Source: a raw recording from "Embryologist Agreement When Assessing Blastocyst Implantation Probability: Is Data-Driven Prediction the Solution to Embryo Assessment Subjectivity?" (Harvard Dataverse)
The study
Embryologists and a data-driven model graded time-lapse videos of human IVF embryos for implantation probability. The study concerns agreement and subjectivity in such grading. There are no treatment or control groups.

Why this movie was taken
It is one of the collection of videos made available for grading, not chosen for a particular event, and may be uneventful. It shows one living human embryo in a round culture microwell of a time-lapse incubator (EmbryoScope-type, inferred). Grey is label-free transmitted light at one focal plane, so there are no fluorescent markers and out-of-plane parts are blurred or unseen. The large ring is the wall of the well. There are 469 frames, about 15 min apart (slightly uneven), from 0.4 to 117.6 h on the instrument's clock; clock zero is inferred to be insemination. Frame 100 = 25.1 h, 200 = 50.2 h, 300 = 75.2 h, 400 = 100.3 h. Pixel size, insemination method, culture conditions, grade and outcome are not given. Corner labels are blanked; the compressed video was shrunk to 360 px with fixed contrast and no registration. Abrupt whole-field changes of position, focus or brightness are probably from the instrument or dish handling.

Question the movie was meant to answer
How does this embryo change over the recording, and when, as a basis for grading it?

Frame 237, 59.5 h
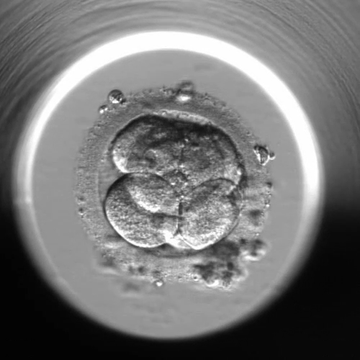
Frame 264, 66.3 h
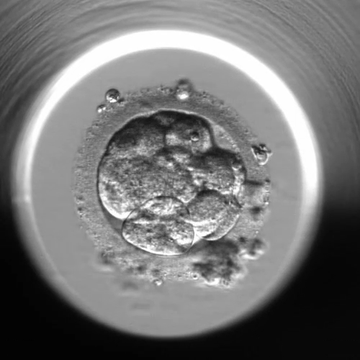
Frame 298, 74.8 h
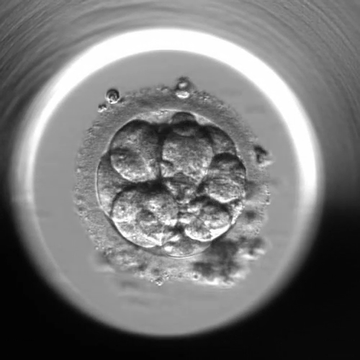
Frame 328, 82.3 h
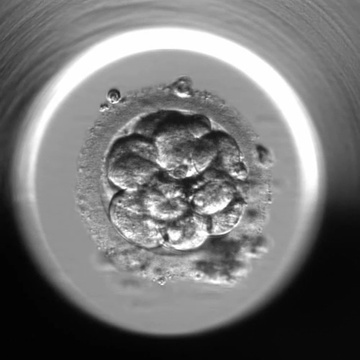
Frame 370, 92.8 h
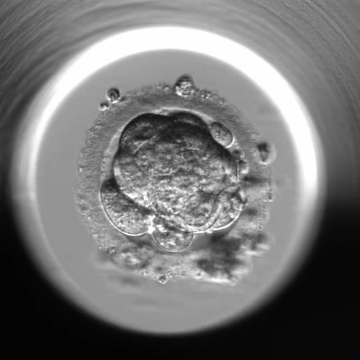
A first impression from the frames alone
The fourth-round laggard is as large as a four-cell-stage blastomere, so its lineage may have skipped or reversed a whole division. Seen: the laggard at 70.5-74.0 h spans about 0.6 of the original egg diameter by rough contact-sheet measurement. It nearly matches the nearest blastomere at 44.7 h, before that cell divided. Equal cleavage would give about 0.63 for one of four cells and 0.5 for one of eight. After the laggard splits near 74.5 h, the largest remaining cell at 77.3 h is about eight-cell size among much smaller neighbours. The notes treat the cell as merely late. They also record that the hidden four-cell blastomere was never seen to divide, and that the notch between upper cells flattened near 59.5 h. Inference: this cell may have missed third-round cytokinesis, been arrested for about a full cycle, or formed by re-fusion of sisters. The first and last would make it binucleate or tetraploid, in an embryo whose other timings look ordinary. Flattening toward the viewer could inflate its apparent size.

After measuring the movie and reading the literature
Oversized late blastomere: skipped division remains untested
In one human embryo a conspicuously large cell splits at about 74.5 hours; its outline and its two products suggest it holds more than an eighth of the egg, but whether it missed a division, re-fused, or was just a large late eight-cell-stage cell cannot be told from this single focal plane.

An egg is cut into smaller cells without growth, so size is a rough clock: an equal quarter has 0.63 of the egg's diameter and an eighth 0.50. The first reader saw a cell at 70-74 h that looked like a quarter and asked whether its lineage had missed a division.

The tests that would decide this cannot be run here: other focal planes, a nuclear count, and continuous tracking. The hidden four-cell blastomere is not cleanly seen to divide, and the rotation at f264-284 breaks the lineage. What follows concerns one cell in one embryo.

The cell is real. In f284-296 it is a smooth closed outline and it splits at about 74.5 h. Hand and automatic contours agree on 0.59-0.62 of the zygote diameter. It matches one of two measured four-cell blastomeres (0.60) and is smaller than the other (0.65-0.70). It exceeds the eight-cell references here (0.47-0.57) and all seven late-cell measurements in three other embryos (0.42-0.55).

Projection could contribute. A flattened cell looks larger, and the front four-cell cell would imply 0.28-0.34 of the egg. But I found no eight-cell-stage cell spreading to 0.60, and the laggard does not shrink before dividing.

Its products first seemed to argue against the quarter-egg reading: together they give only 0.15-0.175 of the egg. A matched control reversed that. Products of a known four-cell blastomere, measured the same way, total only 0.19-0.21; the laggard's are 84-85% of those. The cell is therefore probably between an eighth and a quarter, perhaps about a fifth if the reference was a quarter. The complementary control, products of a known eighth, overlap too much to measure.

Timing points the other way. Visible third-round divisions fall at about 43-48.5 h, so an eight-cell-stage laggard needs a cycle of 26-31 h, within published means of 20-34 h. An undivided four-cell blastomere needs about 41 h, against means of 14-24 h. I also count eight outlines, provisionally, at f196-203. The notch between upper cells flattens and returns; no sister boundary is seen to vanish.

I put a large, late eight-cell-stage cell at about 50%, an undivided lineage at 25%, re-fusion at 15% and other readings at 10%. Cause is untested, and ploidy is unknown. Missed or reversed cleavage is already reported in 7-26% of embryos or blastocysts, so even that reading would add one example of a known kind. The dataset record does not mention it; the paper was not found.

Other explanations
1. The hidden four-cell blastomere stayed undivided, or missed lasting cytokinesis, until 74.5 h (about 25%). For: outline, products' size, its division never cleanly seen. Against: it would need about 41 h (33.5 to 74.5 h) against published four-cell blastomere means of about 14-24 h, though that paper excluded embryos with cycles of two days or more or absent cytokinesis. New outlines at the far right (f193-196) and top middle (f197-200) suggest that it divided, but not securely.
2. Re-fusion of third-round sisters (about 15%). For: the same size evidence; reversal is common in print. Against: the upper notch flattens near f230-238 and is back by f240-249; no boundary between tracked sisters is seen to vanish.
3. Something else, including two overlapping cells read as one or a hidden third product at division (about 10%). One closed outline over f284-296 argues against overlap; overlapping outlines at f297-303 leave a third product open.
4. Instrument artefact: rejected; zona and debris stay in place while the cell divides.

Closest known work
Nearest opened: PMC9356443, reverse cleavage defined as blastomere fusion and failed cytokinesis before eight cells, in about 26% of 1,453 biopsied blastocysts, with no ploidy association and lower blastocyst quality. Same as the rival mechanisms; differs in that no reversal is seen here.
PMC5081708 (opened): lineage-resolved cycle lengths; late fourth-round divisions are ordinary; it also mentions very long cycles, absent cytokinesis and fusion in excluded embryos. No size-based inference in the parts read.
PMC4074839 (opened): reverse cleavage 7%, multinucleation 25%; about 40% of reverse-cleavage embryos made freezable blastocysts.
PMC7571684 (opened): order of fourth-round division and refractile-body tracking; cell size not analysed in the passages read.
PMC5132229 and PMC11151110: search abstracts only.
Left as new: at most one quantified example of an oversized late cell in an embryo that became a blastocyst.

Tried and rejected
My first draft argued from the laggard's small products that it was an eighth. The matched control shows that products of a known four-cell blastomere are underestimated in the same way, so that argument is withdrawn. The opposite control, clean products of a known eighth at f241-248, could not be measured: outlines overlap. A refractile body as lineage tag: seen in the front cell at f178, its right daughter at f184-197, and large upper cells at f247-272, but a round fragment and the rotation make the link to the laggard unsafe. Nuclear counting: not reliable. Direct outline-to-volume conversion: rejected. Ellipse ranges reflect point jitter only, not depth.

